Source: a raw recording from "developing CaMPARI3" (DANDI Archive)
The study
CaMPARI is a fluorescent calcium sensor that violet light converts permanently from green to red while calcium is high. Its fluorescence also dims reversibly when it binds calcium. The authors expressed CaMPARI1 and candidate variants in mice with viral vectors and compared them by two-photon imaging of the visual cortex.

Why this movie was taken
It is one of many recordings made for that comparison. A living mouse (C13, P60) expresses CaMPARI1 from a locally injected AAV; primary visual cortex, 155 µm deep by the recording's name, 950 nm excitation. Left: fluorescence, where a calcium rise appears darker. Right: the same area, with the fall below each pixel's 85th percentile, in noise units, shown as white. The clip lasts 39.73 s: 150 frames about 0.27 s apart, each averaging 8 raw frames, smoothed in time and space. It covers raw frames 3271-4470 of 9640 and was placed using the authors' traces, so it is not a random sample. Motion and bleaching are uncorrected; faint flickering mottle is noise, and movement, bleaching, stray light or vessel shadows can also show. Whether stimuli were shown is not recorded, nor is the scale.

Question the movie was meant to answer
Does CaMPARI1 fluorescence change over time in this field, and if so where, when and for how long?

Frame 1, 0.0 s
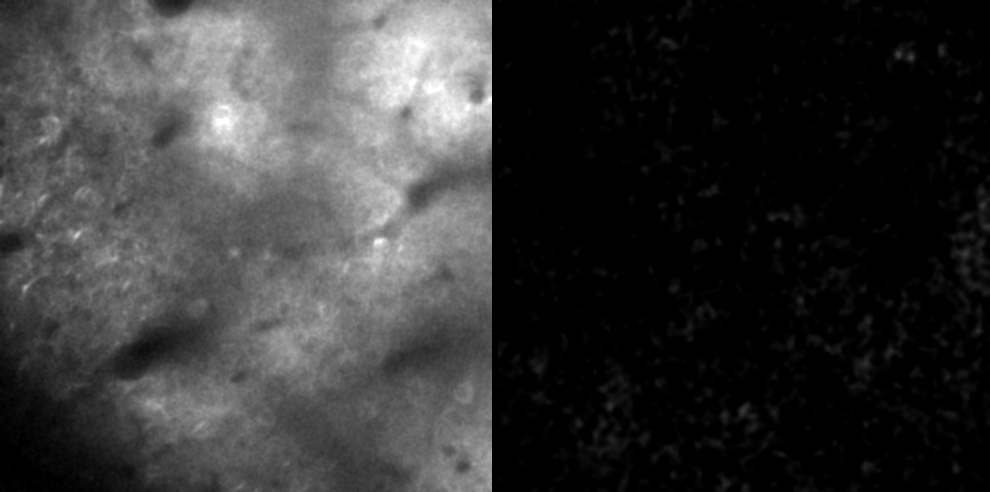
Neurons at one shallow depth, probably layer 2/3, are making CaMPARI1 from the injected virus, so its fluorescence outlines cell bodies and the dense felt of dendrites and axons (neuropil) between them. A few somata appear as rings around a dim centre, as expected if the sensor is kept out of the nucleus. The dark streaks and spots are probably blood vessels, whose plasma and red cells carry no sensor and shade the tissue beneath them. The orientation of the field is not recorded, so upper, lower, medial and lateral here name only sides of this field.

When these neurons fire, voltage-gated channels admit calcium, which binds the sensor's calmodulin domain. Calmodulin then grips its partner peptide and strains the fluorescent protein so that it dims, recovering as pumps and exchangers clear the calcium. Activity should therefore appear as transient darkening: confined to a soma if one cell fires, or spread through neuropil if many inputs and processes are active together.

At this moment the tissue looks close to its resting, low-calcium state. The dimming map holds faint mottle, slightly denser in the neuropil near the lateral edge beside the large vessel and in the dimmer lower tissue, and one small two-lobed cluster in the brightest patch. That cluster could be lingering calcium in one cell, whereas noise explains the mottle equally well.

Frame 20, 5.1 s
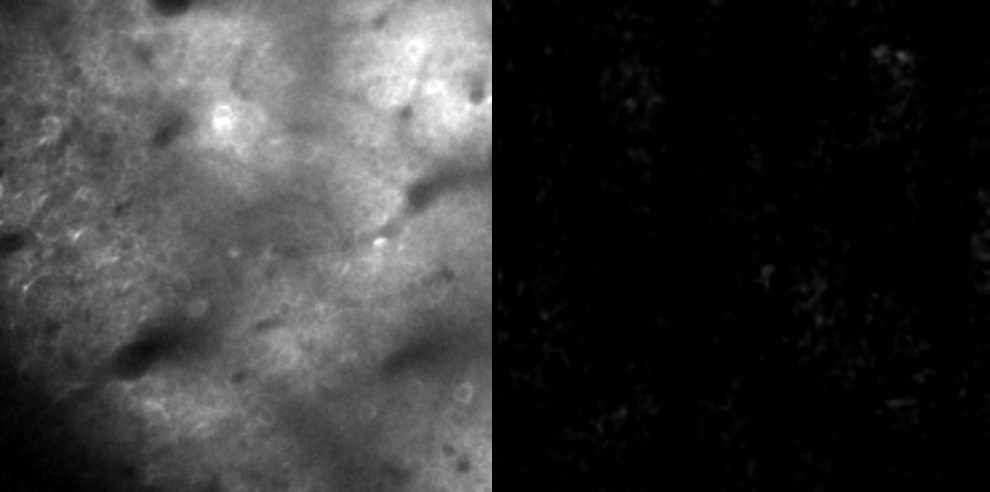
The cortex stays near its resting calcium level, but one site in the brightest patch makes a brief, local calcium-like transient. Just beside the small cluster that has been dimmed from the start, a second spot switches on at about 2.4 s, dims by some 6% near 3.2 s against little over 1% in the surrounding neuropil, and has mostly faded by 5.1 s. A few spikes in one cell, or calcium in a large dendrite, would look like this; the spot is smaller than a whole soma.

Around the same moment the neuropil dims by about 1% in several separate patches, then recovers by 4.3 s. Weak shared synaptic input could do that, but a change this small barely exceeds the flicker.

The original cluster persists throughout, which suits sustained calcium in one cell or a slow local change in the tissue. The ring-shaped somata keep the same outline and contrast over these five seconds, so a shift of the focal plane is not needed to explain either signal.

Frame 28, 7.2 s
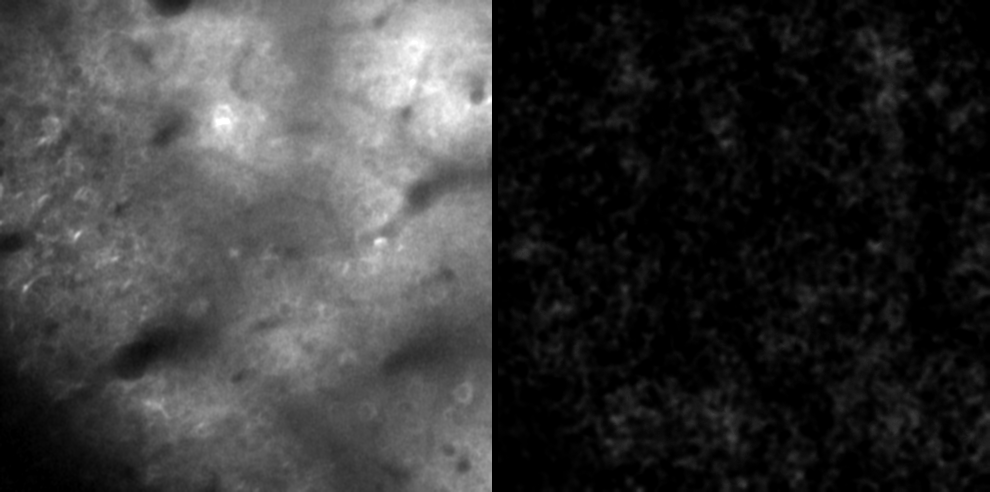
A weak dimming is building up across much of the cortex at once, rather than in any single neuron. It comes in two steps: the neuropil falls by about 1% at 5.9 s, first in the patches that already carried mottle, stays there for a second, and then drops more steeply, so that by 7.2 s the dimming covers nearly the whole field and is strongest in the lower tissue.

If calcium is the cause, many dendrites and axons are probably receiving shared input, each adding a small rise, while no soma yet stands out as strongly firing. The small cluster in the brightest patch does not deepen with this change, and simply becomes harder to tell from the neuropil dimming around it.

Tissue movement is not an obvious cause. The cortex does not slide sideways, and its somata, processes and vessels keep their sharpness as the field dims. A rise in blood volume could also darken tissue broadly, and nothing here measures it directly.

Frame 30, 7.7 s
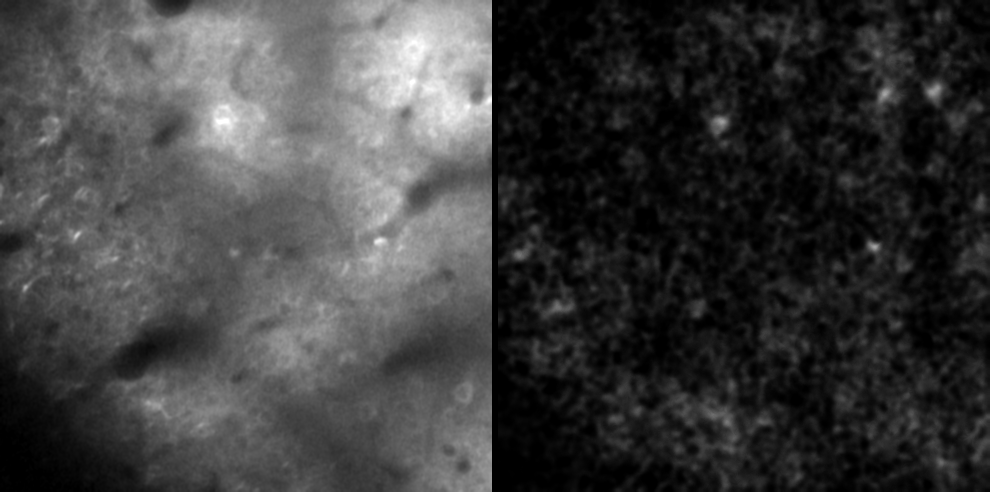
Several small, roughly cell-sized spots now dim above the diffuse neuropil signal, so a handful of neurons may be firing within a population-wide rise in calcium. Between 7.2 and 7.7 s the mottle thickens across nearly the whole field, while compact signals strengthen together at the brightly labelled upper soma, at two places in the brightest patch, and more weakly near the medial edge and at one site in the lower central tissue. Shared synaptic drive could do this: many processes gain a little calcium, while cells that reach spike threshold gain more through their voltage-gated channels.

One signal is less convincing. The sharpest spot forms a crescent along the lower edge of a very bright, compact structure beside the lateral vessel, as a small local shift would produce. The rounder spots fit somatic calcium better, because neither their outlines nor the tissue around them moves or blurs. Whether each spot recovers on its own time course should help decide.

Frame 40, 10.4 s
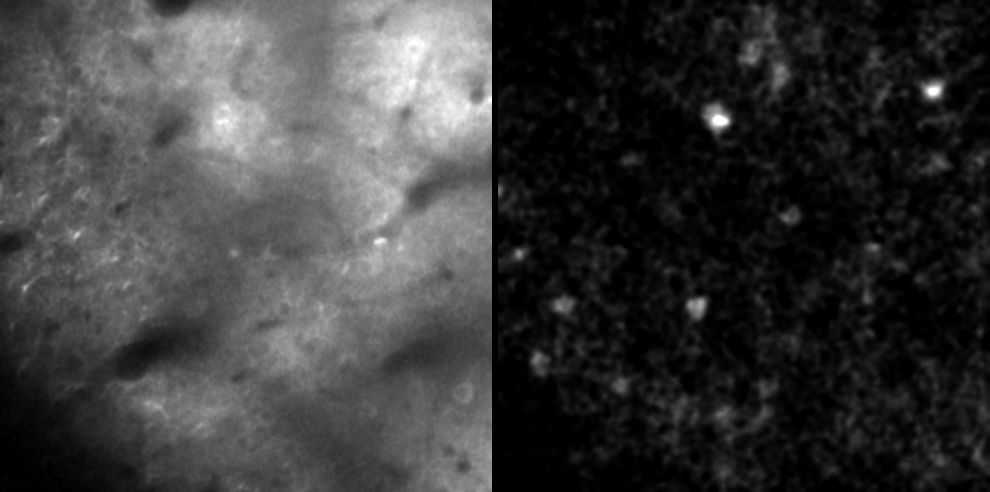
A few neurons now hold a strong, local calcium signal while the shared neuropil signal eases back by about a third. The brightly labelled upper soma dims steeply by 8.3 s and deepens until about 9.6 s, and its fluorescence is visibly lower. One cell in the brightest patch strengthens to 10.4 s, by then about 14% below its resting fluorescence, while its neighbour fades after 8.5 s. Weaker cell-sized signals sharpen in the lower tissue and near the medial edge, and another emerges near the centre, ring-like by 10.4 s, as cytosolic sensor around a nucleus would appear.

These separate time courses favour firing in individual cells over any one movement of the tissue, which stays in register throughout. The crescent beside the lateral vessel weakens, and still looks like displacement.

The neuropil peaks near 8.3 s and begins to recover while some somata are still deepening. Repeated spikes in the cells that reached threshold would keep calcium entering there after the shared input has peaked. Slow calcium release by CaMPARI1, one of its known limits [PMC6202339], could prolong the dimming too, so its duration need not equal that of the spiking.

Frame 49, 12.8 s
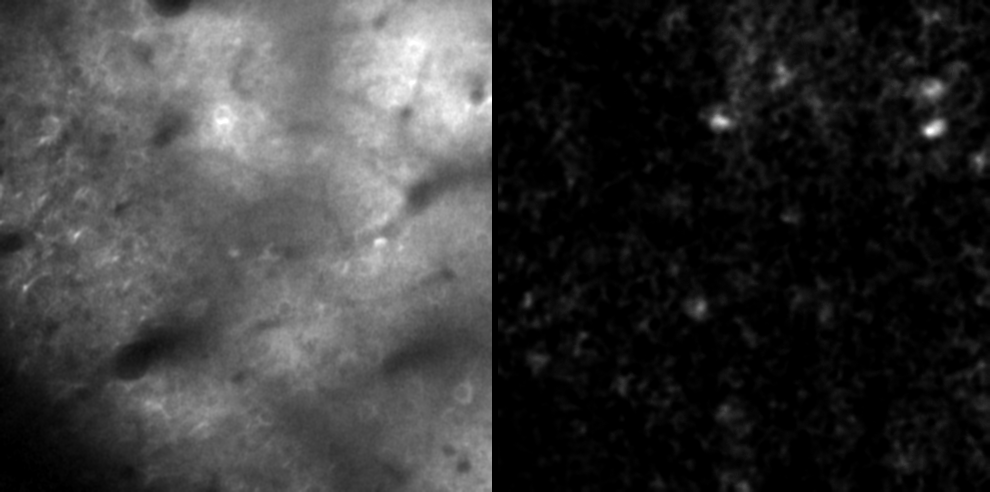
Some neurons recruited during the shared rise are now returning toward resting calcium, while another cell in the brightest patch starts its own transient. The new cell dims faintly at 12.0 s and strongly by 12.8 s, just as the active cell near it weakens. One uniform movement or focus shift would hardly produce such opposite changes in neighbouring cells, so separate firing is more likely.

Recovery is slow and uneven. The dimming at the brightly labelled upper soma narrows but stays strong, the lower central cell has lost part of its signal, and the weaker cells near the medial edge are fading. Pumps and exchangers are probably removing calcium as spiking declines, with slow release from CaMPARI stretching the tail. The neuropil has recovered only about half of its dimming, so the late cell could be answering either its own inputs or the remainder of the shared drive.

A cell-sized site at the lateral edge, dimmed since about 8 s, strengthens again from 11.7 s and reaches about 10% below rest. It lies beside a vessel, but the vessel neither moves nor widens, so calcium is a fair explanation.

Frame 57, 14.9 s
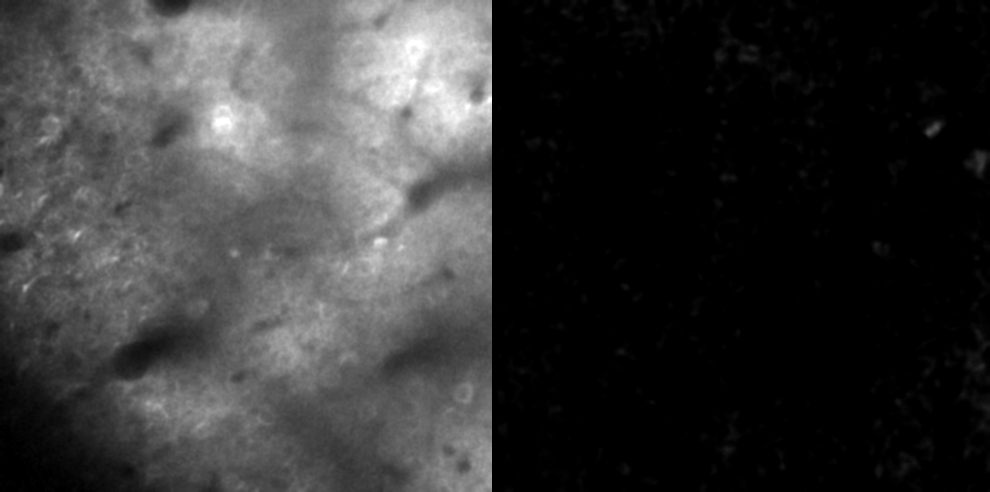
The cortex has fallen to its quietest level so far: active somata have largely recovered, and diffuse neuropil dimming has almost vanished. The late-starting cell in the brightest patch dims by about 15% near 13.3 s, stays strong until 13.6 s, then fades to a small remnant by 14.9 s. The cell near it, the brightly labelled upper soma and the lower central cell fade before it, consistent with each cell clearing calcium after its own burst of activity.

One more site joins late. Near the medial edge, a compact spot dims between about 12.5 and 14.7 s, peaking with the late cell in the brightest patch, when most other cells are already recovering.

The neuropil returns to within half a percent of its starting brightness by 14.9 s. Somata and processes stay equally sharp as it brightens, so a lull in shared input and clearance of calcium explain the change better than a returning focal plane.

The signal at the lateral edge outlasts the general clearing, which suits lingering calcium in one cell.

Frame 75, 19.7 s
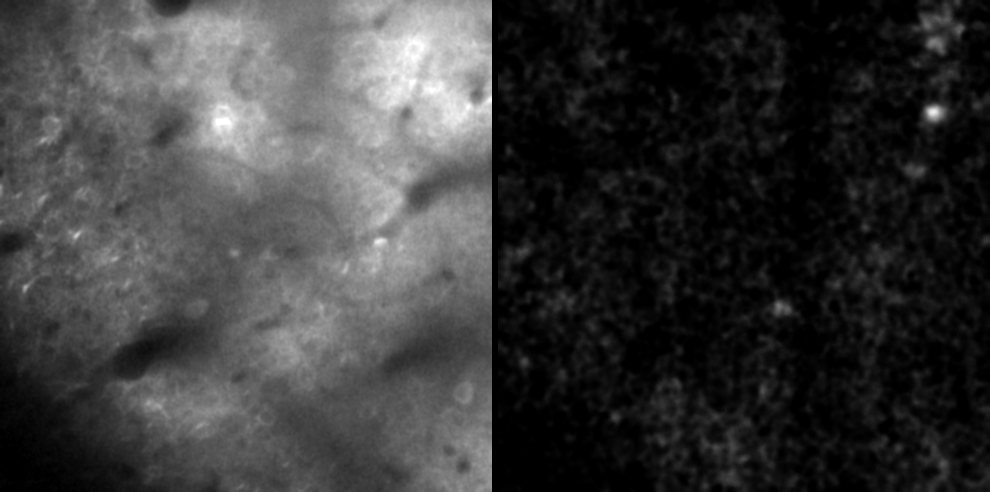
The cortex rests for about four seconds, then enters a second episode in which one neuron probably fires within another shared rise in calcium. The last remnants, including the signal at the lateral edge, fade by about 16.5 s, and the tissue stays near its calcium floor through 18.1 s. Faint neuropil mottle returns at 18.9 s, then covers most of the field by 19.7 s.

Within that last 0.8 s, a compact, round signal appears in the brightest patch. It lies between the two cells that were active there in the first episode and is centred on neither, so a third cell is probably responding. Weaker spots accompany it nearby and in the lower central tissue, where the site is again not the one that dimmed before. The brightly labelled upper soma shows no signal above its surroundings yet.

The ring-shaped somata keep their contrast as the broad dimming starts, so the diffuse part does not look like a loss of focus. Whether the single strong spot keeps a time course of its own should be the better test of firing.

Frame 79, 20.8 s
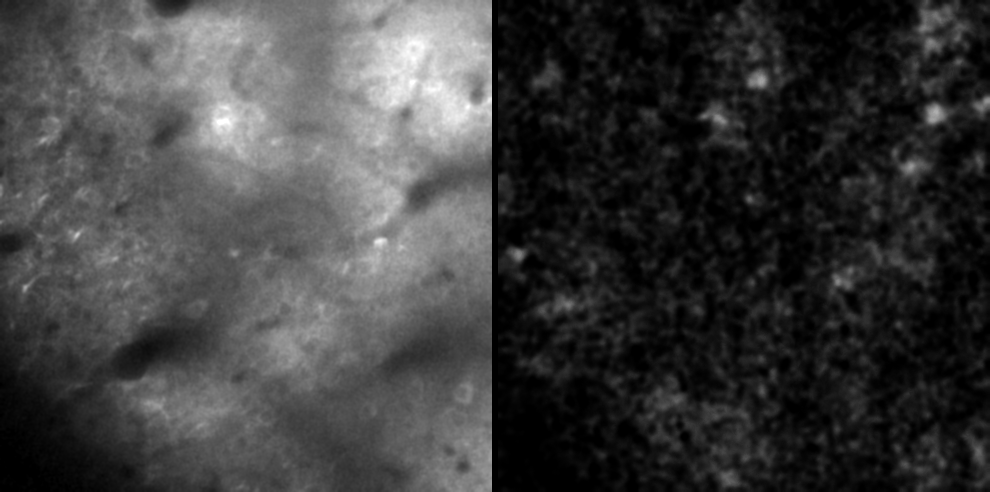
The second episode is spreading to more sites, while the cells that led it are already falling back toward resting calcium. The round signal in the brightest patch holds until about 20.0 s, then weakens by 20.8 s, and the lower central spot sinks toward the level of the neuropil. Meanwhile the neuropil dims to about 3% below rest, and new signals build from about 20.3 s: one beside the brightly labelled upper soma, one at that soma itself, weaker ones below the brightest patch and in more central tissue, and one at the lateral edge.

The leading cell recovers as the mottle grows, so its dimming does not simply follow the field-wide change, which favours its own calcium transient. Staggered recruitment by shared input could explain the later sites, with each cell reaching spike threshold when its own share of that input is large enough.

The tissue neither slides nor blurs over this second, so these cells are unlikely to be leaving the focal plane. The upper soma's signal is still irregular and partial, which fits the start of a transient.

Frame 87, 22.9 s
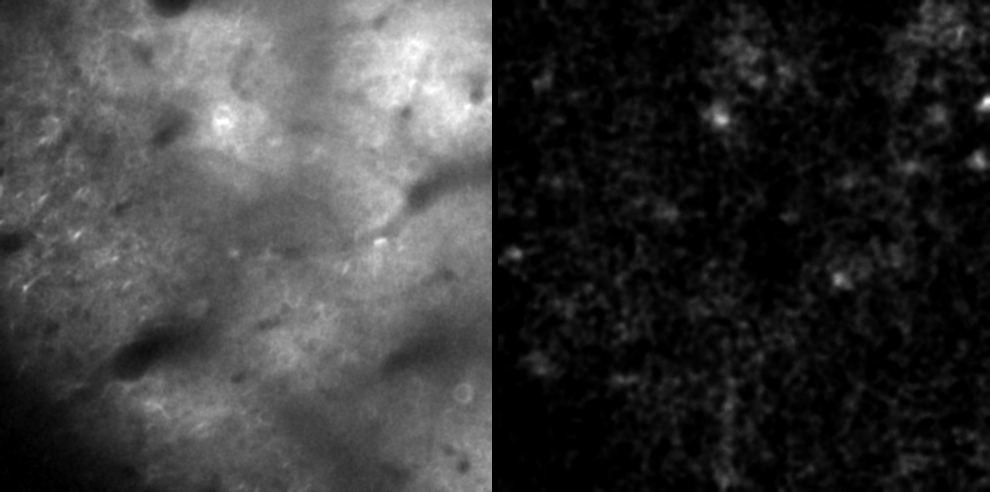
The brightly labelled upper soma probably fires within the second episode and then begins to recover, while shared neuropil calcium is already falling. Its dimming steepens between 21.1 and 21.6 s, gathering into a compact signal that holds until about 21.9 s and weakens somewhat by 22.9 s. It stays strong while the surrounding mottle thins, as a calcium transient in one cell would.

The other cells keep their own timing. The site beside the upper soma and the earlier leader in the brightest patch fade, the cell below that patch weakens after about 21.9 s, and the more central one, which peaks near 22.2 s at about 14% below rest, outlasts it. Continuing spikes or slow calcium release from CaMPARI could explain that tail.

Two compact signals at the lateral edge strengthen by 21.6 s and persist, dimming by about 15% and 12%. Both lie near vessels, but the tissue there shifts by no more than a small fraction of a cell, too little to produce losses of that size, so calcium in two cells is more likely.

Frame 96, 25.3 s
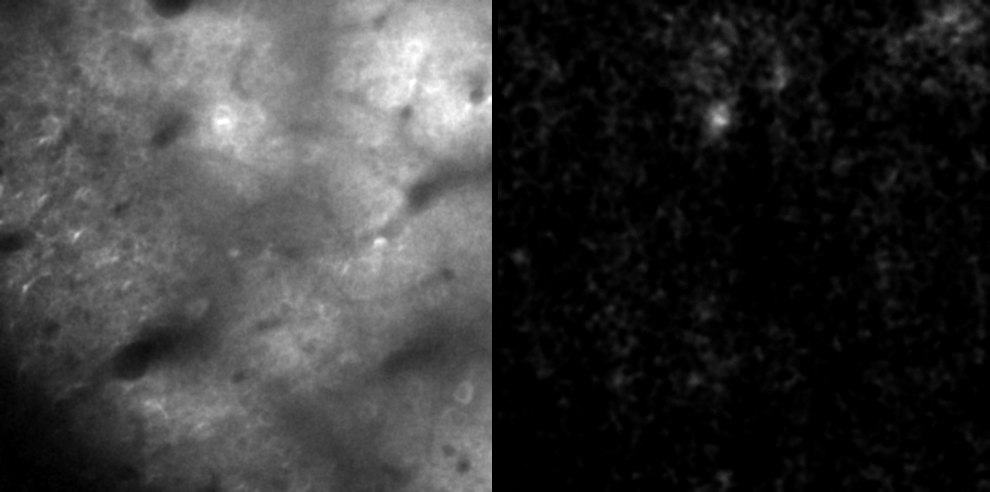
The brightly labelled upper soma probably fires again, or receives a second burst of spikes, while most of the second episode dies away. Its dimming, partly recovered at 22.9 s, deepens and widens until about 24.5 s, then weakens by 25.3 s. Renewed calcium entry before the first load had cleared would explain this second peak. The neuropil around the soma deepens slightly with it, and the field as a whole pauses in its recovery near 24.0 s, so a smaller second wave of shared input may have driven the cell.

Elsewhere, calcium is probably returning to baseline. The more central cell is half recovered by 24.0 s. Of the two lateral-edge signals, one is half recovered by about 24.3 s and the other a second later. Neuropil mottle then clears from the central and lower tissue, lingering mainly in the brightest patch and above the upper soma.

The other somata keep the same outlines and contrast, so the upper soma's second dimming is better explained by calcium than by its sensor-poor nucleus moving into focus.

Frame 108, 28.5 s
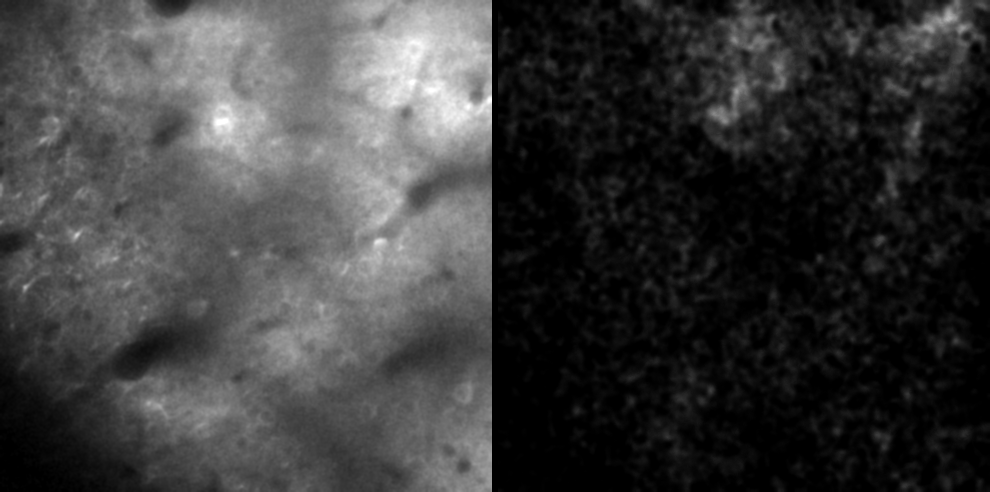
The brightly labelled upper soma recovers nearly all its fluorescence, the cortex quietens for about a second and a half, and then a third shared dimming begins. The soma's signal collapses to a faint patch by 25.9 s and is hard to tell from its surroundings after 26.4 s, so its second transient probably ended as pumps and exchangers cleared the calcium. The neuropil stays about 1% below its earlier floor, mainly in the tissue above this soma and in the upper lateral corner. From 28.0 s the dimming thickens there, and by 28.5 s it covers most of the field at about 2.5%, as renewed synaptic input could cause.

No neuron clearly fires yet. The new signal at the upper soma is an irregular arc that merges with the dimmed neuropil above it, and the streaks near the lateral vessel follow the edge of the brightest patch. Neither has the filled, round shape of the earlier somatic transients.

Neither region is displaced, and the ring-shaped soma near the lower lateral edge keeps its contrast, so this looks like another dimming of the neuropil itself, strongest in one patch.

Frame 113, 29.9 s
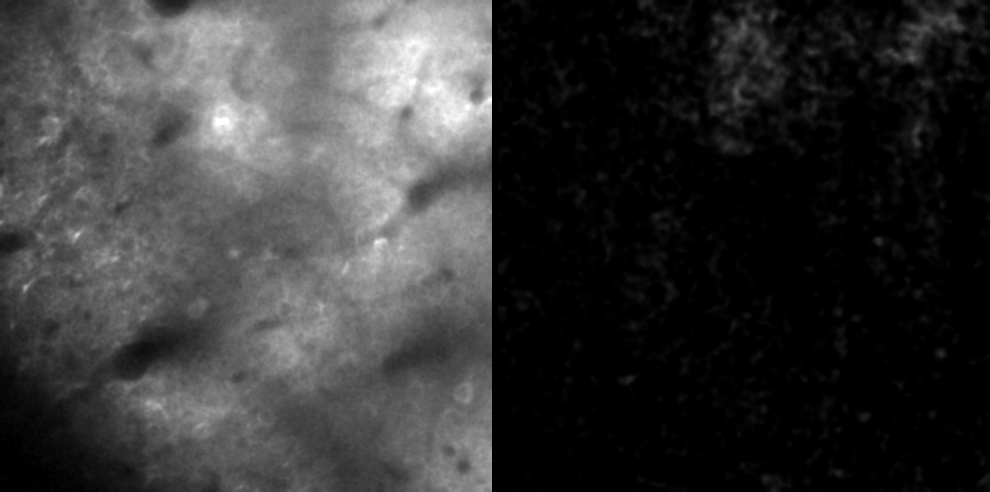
The third shared dimming fades without any neuron clearly firing. If it was calcium, the input probably stayed too weak or too brief to bring these cells to spike threshold, and pumps and exchangers cleared the small load from thin processes. The neuropil mottle holds until about 28.8 s, then thins steadily, and by 29.9 s central and lower tissue is almost clear.

The upper soma's irregular arc never gathers into a compact somatic signal. It breaks up with the mottle, as does the streak beside the lateral vessel, which suits neuropil better than firing of that soma.

The whole episode lasts about two seconds at half depth, clearly shorter than the first two, and the somata stay equally sharp as it ends, so a returning focus is not needed to explain the recovery.

Weak dimming persists in the neuropil around and above the upper soma and in the upper lateral corner, where it also lingered before this episode. That suggests a slow local change: sustained weak activity in these patches, or a slow change in the tissue.

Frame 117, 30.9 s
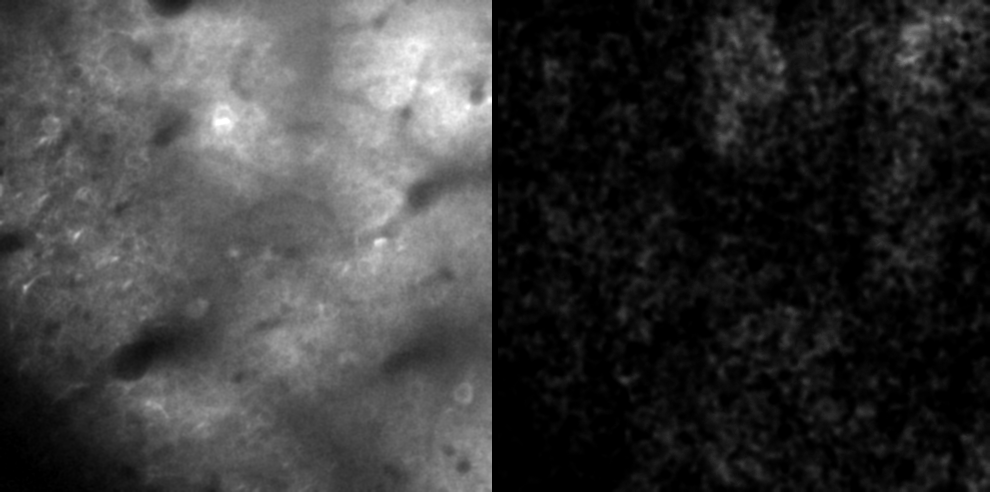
A fourth shared dimming is starting, again as a broad neuropil change with no neuron clearly firing. Central and lower tissue is nearly clear at 30.1 s. Weak mottle returns by 30.4 s and spreads over most of the field by 30.9 s, thickest around and above the upper soma, in the brightest patch and in a strip below it. Renewed synaptic input onto many dendrites could produce this, each process gaining a little calcium.

One small site in the upper part of the brightest patch strengthens steadily. It could be a cell starting a transient, but it is still irregular and merges with the surrounding neuropil. The upper soma shows no compact dimming of its own.

The ring-shaped soma near the lower lateral edge keeps its size and contrast as the mottle grows, so the broad dimming does not look like a loss of focus. A change in blood volume remains possible, although the visible vessels do not widen. The lasting dimming above the upper soma ends close to the shaded strip beside it, so that shadow may help to shape its border.

